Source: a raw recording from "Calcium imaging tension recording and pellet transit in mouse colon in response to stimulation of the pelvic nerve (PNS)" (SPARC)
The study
The authors stimulate the pelvic nerve of excised colons from adult mice to determine its effects on colonic motility, using calcium imaging, tension recording and pellet transit. The colon is flushed of contents and perfused with oxygenated Krebs-Ringer at 35 degrees.

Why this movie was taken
It is one of many recordings of the middle colon, made with GCaMP in interstitial cells of Cajal (ICC), cholinergic neurons or nitrergic neurons. Here GCaMP6f is in Kit-positive ICC (grey, brighter when calcium rises). Stimulation is 20 Hz for 10 s; its onset is not stated. Single widefield view, so out-of-focus light is included; "20x" is in the file name, but the scale is uncertain. "Mp45" probably means a male aged 45 days. There are 479 frames, each the mean of 5 (about 0.25 s), covering about 120 s if 0.05 in the file name is seconds per original frame; averaging can blur fast events. Movement and bleaching are not corrected, so tissue shifts or focus changes can alter brightness. One contrast is used throughout, gamma 0.8. The recording was not selected for what it shows.

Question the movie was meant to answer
Does calcium signal in Kit-positive ICC, or the position of the tissue, change during the recording with pelvic nerve stimulation, and if so when and where?

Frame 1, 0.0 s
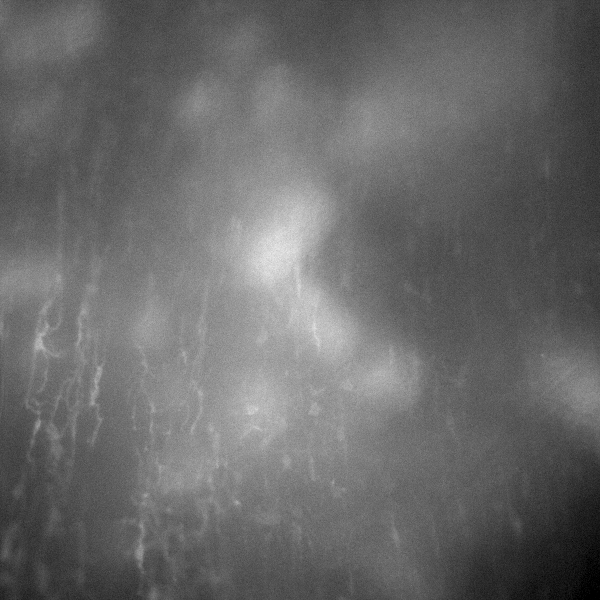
The tissue is the wall of an excised mouse colon, in which Kit-positive ICC form networks among and between the muscle layers. From other work, ICC release calcium from their endoplasmic reticulum, which opens Ano1 chloride channels; the resulting depolarization spreads through gap junctions to smooth muscle and favours contraction. Enteric motor neurons tune this: cholinergic input generally raises ICC calcium activity, while nitric oxide suppresses it [PMC6416298]. The pelvic nerve carries parasympathetic fibres that drive enteric neurons, so stimulating it tests whether that command reaches ICC, and whether excitation or inhibition dominates. Muscle movement could follow.

Here, slender ICC run mostly parallel, as expected of ICC lying along muscle fibres. Some have kinked, branching processes, and a few compact or angular profiles lie between them; these may be cell bodies, or ICC of another class, such as the pacemaker networks at the myenteric plexus or along the submucosal border. The sharpest cells are on one side of the field, either because they are already active or because the wall is not flat. The broad, hazy patches are out-of-focus signal, perhaps from deeper tissue, and cannot be assigned to individual ICC.

A single frame cannot separate raised calcium from high reporter expression or better focus, so the brighter cells are not necessarily firing. This is a starting reference, with the stimulus state unknown.

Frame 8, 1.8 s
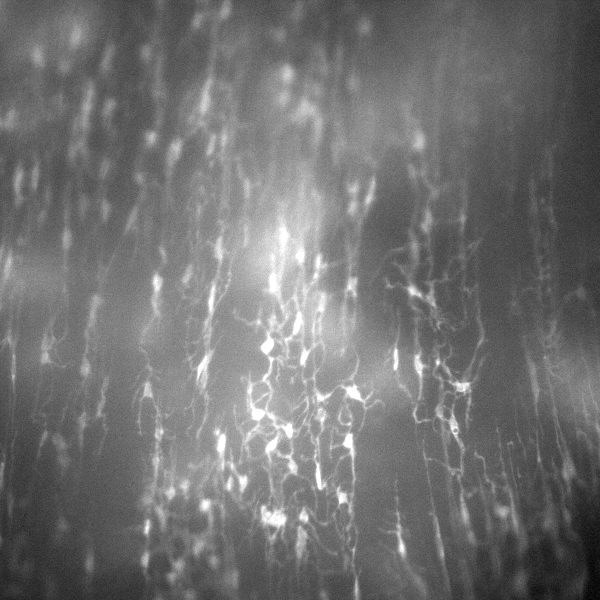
A calcium wave is sweeping through the Kit-positive ICC, recruiting neighbouring cells in sequence across the long axis of the parallel cells. The first group was already lit at the start; signal then rose beside it, filled the central branching network by 1.0 s and reached the opposite side by 1.3 to 1.8 s. Meanwhile, kinked processes in the first group dimmed, suggesting that calcium there is already falling. In the central network, fine processes appeared at 0.5 s, before the cell bodies became intense.

Landmark cells barely shifted, so this is mainly a calcium rise rather than refocusing.

Such ordered spread suggests electrical coupling, probably with depolarization opening calcium channels and triggering store release. In mouse colon, single intramuscular ICC fire irregularly at many separate sites [PMC6416298], whereas submucosal pacemaker ICC fire in rhythmic waves that cross their network and depend on voltage-gated calcium entry [PMC7806270]. The coordinated wave therefore points to a pacemaker network, submucosal or myenteric; shape alone cannot decide which, and spindle-shaped intramuscular ICC may lie alongside. Sequential neural excitation remains possible, and the wave cannot yet be linked to stimulation.

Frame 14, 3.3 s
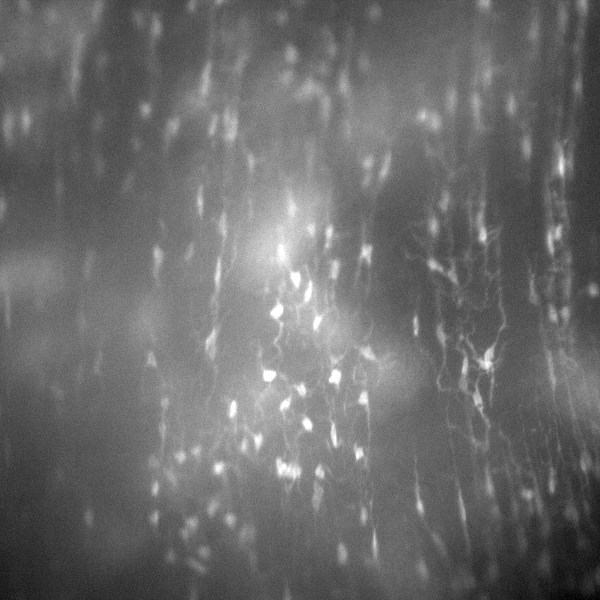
The muscle now appears to contract just behind the calcium wave. From 2.0 s the ICC are carried steadily along their own long axis, and cells spaced along that axis draw together by several percent, while the central and neighbouring networks move apart sideways. Shortening one way and widening the other fits contraction of the muscle layer parallel to these cells better than simple drift, although a pull from outside the field could add to it. Onset soon after the ICC lit up fits depolarization passing to smooth muscle, but a shared neural drive could explain both.

The wave meanwhile reaches the far edge, where parallel ICC brighten from 2.3 s, as the first group fades. In the central mesh, cell bodies stay bright while fine processes fade. Motion and defocus cause some of that loss, but processes probably also clear calcium faster, having more membrane per volume. No link to stimulation is established.

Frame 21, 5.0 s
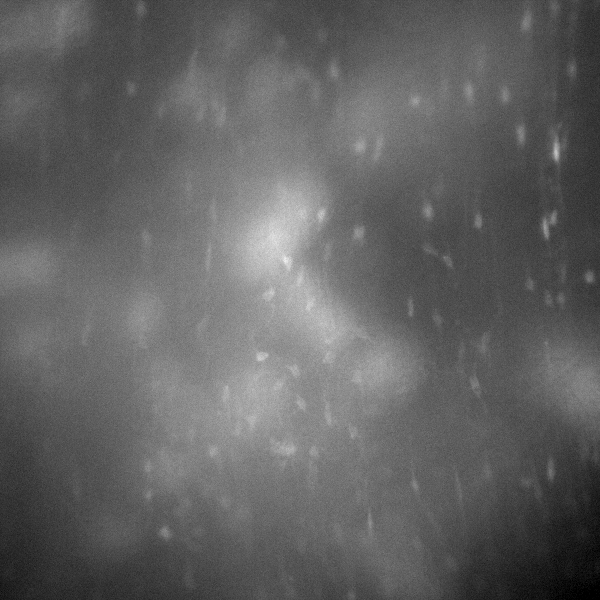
The Kit-positive ICC network is shutting down in roughly the order it was recruited, as expected when each cell's calcium transient runs its course. Fine processes in the central mesh are nearly gone by 4.0 s, while those in the neighbouring network last a little longer; by 5.0 s most cell bodies are dim too, and the late-recruited ICC at the far edge are among the brightest left. Many fading cells keep compact outlines and the broad haze persists, so calcium decline is a better explanation than defocus or lost illumination, though defocus may contribute. Repolarization probably closes calcium channels while SERCA and membrane pumps clear the cytosol; active nitrergic inhibition could also help.

The tissue keeps moving along the cells' axis, but more slowly after 4.0 s. Cells far apart along that axis now travel nearly together, so little further shortening is evident here; contraction outside the field may be pulling this region. The source of the haze remains unresolved, and nothing here dates the stimulus.

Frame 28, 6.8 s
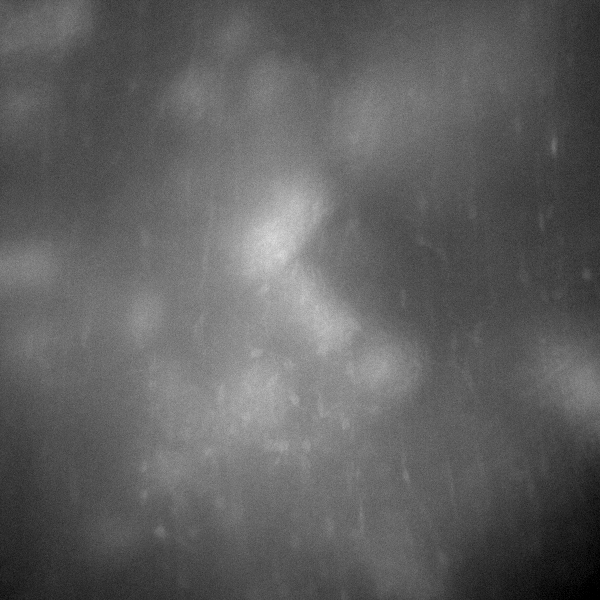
The ICC have now returned most of the way to resting calcium, closing a network-wide transient of about four to five seconds per cell. Most cell bodies beside the late-recruited edge lose their signal between 5.0 and 6.0 s. The spindle-shaped ICC at that edge, among the last to light up, fade more gradually and one still stands out at 6.8 s. It stays narrow and sharp as it dims, so calcium clearance explains the loss better than defocus. The order is not strict, because a few central-mesh cell bodies also remain faintly visible. Differences in store reuptake or membrane extrusion could explain them.

The tissue now creeps slightly sideways as well as along the cells' axis, and unevenly, so some deformation probably continues. The broad haze neither fades nor moves with these ICC, so it is probably background from another layer rather than this network's activity. No new wave follows, and recovery alone cannot show nitrergic inhibition or date the stimulus.

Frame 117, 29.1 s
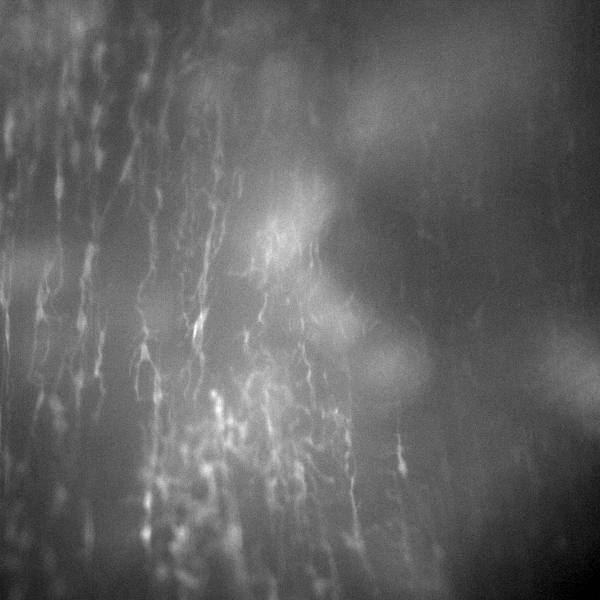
The ICC network is firing rhythmically, with calcium waves about 9.4 s apart and a cycle of wall movement attached to them. Since 6.8 s, two more waves have crossed from the same first group to the far edge, each taking a little under 2 s and peaking at about 12 and 21 s; after the peak at 12 s the wall again shortened along the cells' axis by roughly 6%. The wave at 21 s is already decaying at 22.3 s, its processes dimming before cell bodies and the far-edge ICC lasting longest. The network is nearly silent from 25.6 to 27.4 s. Then the first group lights at about 28 s, and by 29.1 s the central mesh has followed, again with processes ahead of most cell bodies, while the far side is still quiet. This repeated direction suggests a consistent leading region, inside or outside the field, probably coupled through gap junctions.

The tissue shifts along the cells' axis as calcium falls and stops near 24.9 s. It drifts back slowly during silence, as expected of muscle relaxing once ICC drive ends, but faster once the next wave starts, so passive relaxation is not the whole explanation; muscle outside the field may pull too.

Waves repeating over more than 20 s cannot all fall within one 10 s stimulus, so this rhythm is probably intrinsic, though rhythmic enteric neural input remains possible. Stimulation might still modulate its rate or strength.

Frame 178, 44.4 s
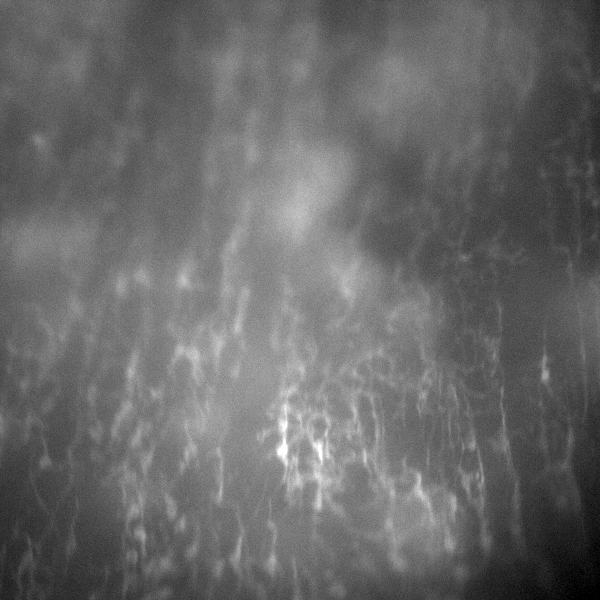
The wall makes a large movement that begins while the ICC are silent, and the pacemaker then speeds up. After the wave peaking near 30.6 s the usual quick shift along the cells' axis does not come: the wall lies still from about 32 to 34 s. At 34 s, with the network dark, the whole field slides sideways toward the first-recruited side for about 1.5 s. It then reverses and is carried toward the late-recruited side by roughly a quarter of the field by 43.5 s. Local ICC cannot have started this, because their next wave begins only at about 36.9 s. A pull from outside the field or nerve-driven contraction of the other muscle layer is more likely.

That wave crosses the field in under 1 s, less than half the earlier time, and is bright on both sides by 38.4 s. Processes fade first, leaving compact cell bodies at 40.2 s and near silence by 42.7 s. Another wave starts near 44.0 s, so start-to-start spacing falls from about 9.3 s to 8.7 and then 7.2 s. Whether the waves are stronger cannot be judged through the blur and refocusing.

In mouse colon, pelvic stimulation sets off a large neurogenic contraction, with a distal pre-contraction about 2.5 s after onset [PMC11937701]. In two neuronal recordings from this dataset, wall movement steps up at about 32 to 33 s. A stimulus near 30 s would fit, but that is a guess; spontaneous contractions can look similar.

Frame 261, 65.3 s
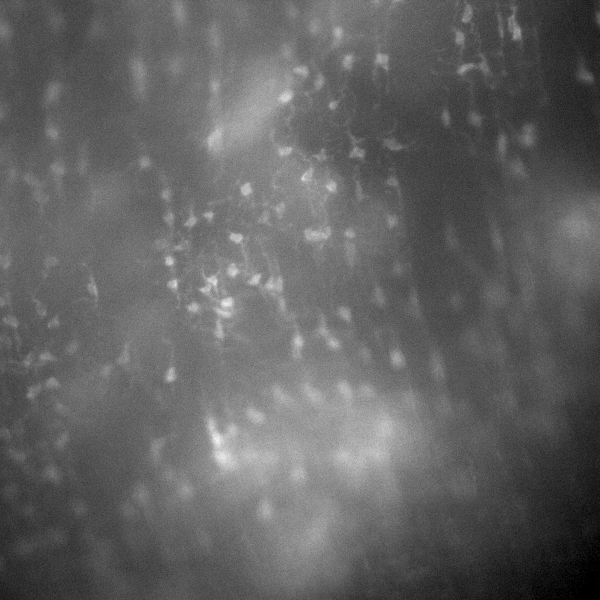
The muscle now goes through a large, sustained contraction while the ICC pace at their fastest. From 44 to about 55 s the wall shortens along the cells' axis by roughly 14% and widens across it, and the mesh is carried along that axis by about a quarter of the field, coming to rest near 61 s. It also slides back toward the first-recruited side, partly during silence. Shortening that continues through several ICC cycles suggests sustained drive to the muscle, probably from enteric neurons, with the ICC rhythm riding on it. Spontaneous neurogenic contractions of the mouse middle colon also have an initial displacement, a larger local contraction and a slow return [PMC11937701].

Waves now start every 6.2 to 6.4 s, against about 9.4 s in the first 30 s, so the pacemaker has been accelerated, not left alone. Cell bodies fade from 58.5 s to near silence by 61.8 s, processes reappear at 62.8 s, the mesh is bright at 63.5 s, and by 65.3 s mainly compact cell bodies remain lit. Processes on both sides of the mesh appear together, and no wave from 51 s on shows the earlier one-way sweep; faster coupling or several leading sites could explain this.

From about 55 s a few compact bodies stay lit between waves. Blurred ICC within the lower haze flash with the wave, so not all haze is unrelated background. Stimulus timing remains unknown.

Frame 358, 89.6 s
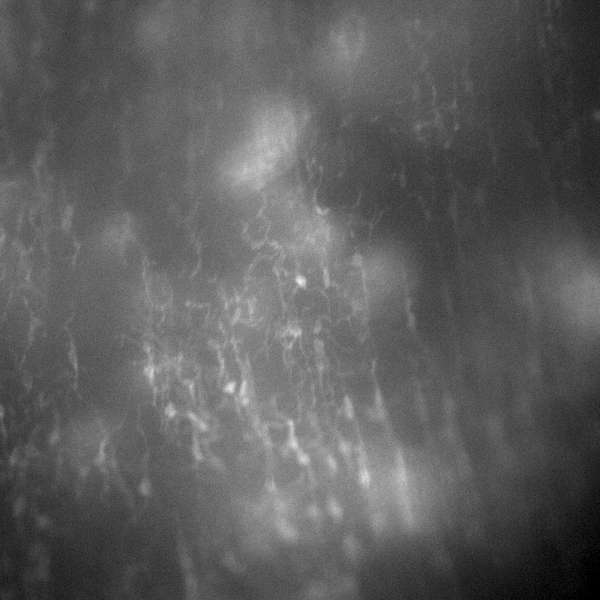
The muscle is relaxing from its large contraction while the ICC network keeps cycling, now very gradually more slowly. Since 65.3 s the mesh has come back along the cells' axis toward its original place by roughly a sixth of the field, and between 65 and 83 s the wall re-lengthens along that axis by about 15%. Most of the lengthening comes between waves, and the wall briefly shortens again with each wave, so rhythmic ICC-linked contractions are superimposed on falling tone. The mesh also swings sideways while ICC are active and returns as calcium falls.

Fine processes light across the mesh and both flanks at 82.8 s and again at 89.6 s, 6.8 s later, compared with about 6.4 s near 65 s. Cell bodies follow by 83.6 s and outlast the processes until near silence at 88.9 s. As at 62.8 s, no clear one-way sweep is resolved.

A few cell bodies, one strikingly, stay lit through the silent phase. The most striking lies in the mesh beside a clustered, multi-lobed profile; what appears to be the same cell was bright with its neighbours at 13 s but nearly dark in the silence at 16 s. High reporter expression alone is therefore an unlikely explanation; slower reuptake or extrusion, more calcium entry, or better focus could explain it. Neither the relaxation nor the residual calcium dates the stimulus.

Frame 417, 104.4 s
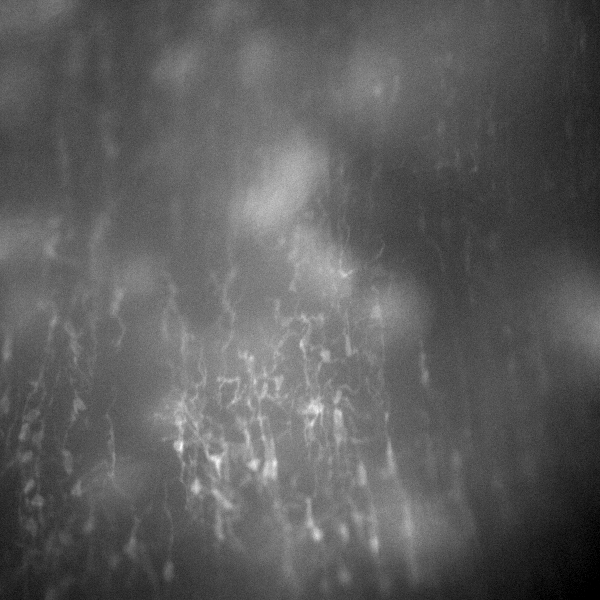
The ICC network still cycles, and its one-way spread is returning. At 97.7 s processes and cell bodies are bright across both flanks. The first-recruited flank then dims first, while ICC along the opposite edge stay bright to about 100.2 s. After near silence, the next wave at 104.4 s has lit the first-recruited flank and central mesh but not the far side. The delay across the field grows from about half a second at 89.6 s to over 1 s in this wave. Starts are now 7.1 and then 7.6 s apart, continuing a steady lengthening since about 60 s, so the pacemaker is slowing. Slower pacing and a single leading side are coming back together, as if extra drive to the network were wearing off.

Several cell bodies stay lit through silence, and at 104.4 s processes rise before most of them brighten.

The wall continues back along the cells' axis toward its original position, partly during silence, so local ICC firing does not drive all of it. The first-recruited flank and mesh sit several percent closer sideways, suggesting shortening across the cells' axis, perhaps by the perpendicular muscle layer, or shear. This gradual recovery has no sharp start that could mark the stimulus.

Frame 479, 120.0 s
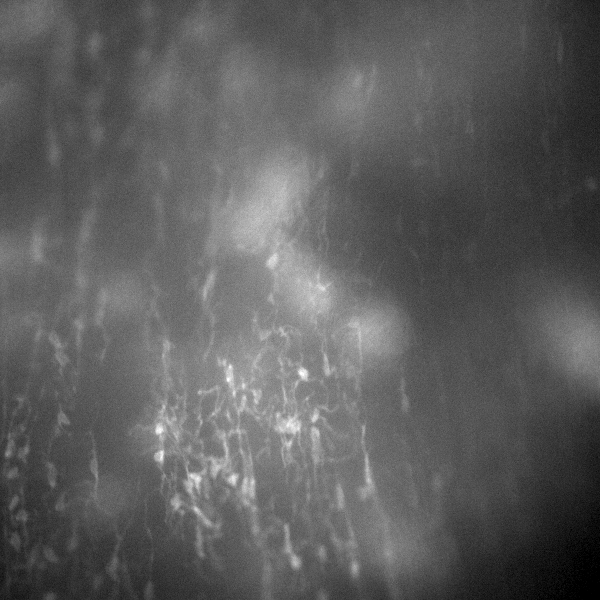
The ICC network runs through another full pacemaker cycle and begins the next, spreading one way as clearly as at the start. By 113.2 s calcium is high across the first-recruited flank and mesh; the far edge brightens at 114.0 s, almost 2 s behind the first flank, and fades last, after 116.5 s. At 119.2 s fine processes reignite on the first-recruited side, and by 120.0 s the mesh follows while the far edge stays quiet. Two cycles since 104.4 s average about 7.5 to 8 s, slower than before but still faster than the 9.4 s of the opening waves. The same few cell bodies stay lit through silence. At least one of them seems to have cleared its calcium in the early silences, so this is probably a changed calcium balance or focus and not a fixed property of the cell.

The wall moves along the cells' axis until about 115.0 s, shortening by roughly 3%. It lags the calcium peak, returns by about 118.2 s and starts again at 120.0 s, supporting muscle contraction and relaxation following ICC drive. Most of the sideways displacement was complete by 113.2 s. The large hazy patches drift the same way as the wall but persist through silence, so they are probably another, out-of-focus layer of it.

Nothing new in this interval marks pelvic stimulation; the network looks part-way back to its opening state.

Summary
Kit-positive ICC form a coupled pacemaker network. From other work, their calcium release opens Ano1 channels, and the resulting depolarization spreads to muscle. Here the network fired throughout: signal rose first in fine processes, then 0.2 to 0.4 s later in most cell bodies, and cleared in that order over about four to five seconds. Wall movement usually followed each wave with a lag, but not after the wave at 30.6 s.

The first four waves start about 9.4 s apart. Spacing then falls to 8.7 and 7.2 s, reaches its shortest, 6.2 s, at 50 to 57 s, and lengthens steadily to about 7.5 s by the end. One-way crossing takes 1.5 to 2.2 s early, under 1 s at 37 s, is unresolved from about 51 to 83 s, and returns to 1.8 s by 112 s. The wall slides sideways from 34 s and by a quarter of the field by 43.5 s, shortens along the cells' axis by about 14% from 44 to 55 s, is farthest displaced near 61 s, and then re-lengthens and returns, though not completely, by 120 s. The pacemaker therefore looks intrinsic but adjustable.

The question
Yes, both calcium activity and wall position change, but the link to pelvic stimulation is probable, not proven. The first change is the wall: it moves at 34 s, across the whole field, while ICC are silent, about 3 s before their next wave. Local ICC did not start it. From 37 s, ICC across the visible network fire faster and more nearly together. A sustained contraction follows, then slow recovery of wall position, rhythm and wave direction.

This sequence resembles the neurogenic contraction that pelvic stimulation evokes in mouse colon, with a distal pre-contraction about 2.5 s after onset [PMC11937701]. Two neuronal recordings from the same dataset show wall movement stepping up at 32 to 33 s. A stimulus at about 30 s, with excitation dominating, would fit. That is a guess: the onset is unstated, there is no unstimulated control, and spontaneous contractions look similar. Amplitude cannot be compared reliably because focus changes.

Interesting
1. The ICC network lost its visible one-way spread while firing fastest and regained it as the rhythm slowed, in step over sixteen waves. Neural drive may have recruited several leading sites or speeded conduction; large displacement also brings other cells into view. The pattern is fairly certain, the cause is not. Motion-corrected activation maps over a wider field, with and without atropine or gap-junction block, would test this.

2. The wall moved before the ICC did, after a wave that brought no contraction. Brief inhibition and then excitation by motor neurons could explain both, or simply a pull from contracting colon outside the field. The order is certain; the cause is unknown. Imaging muscle and ICC together with tension recording, and adding tetrodotoxin or a nitric oxide synthase blocker, would separate these.

3. A few cell bodies stayed lit through silent phases from about 55 s to the end. One was probably a mesh cell that had gone nearly dark in the silence at 16 s. Fixed high reporter expression is therefore unlikely to explain it; slower calcium clearance, more calcium entry, or focus could. Confidence is moderate, because identity rests on its neighbours. Ratiometric calcium imaging, then Ano1 and Kit staining of the same cells, would test this.

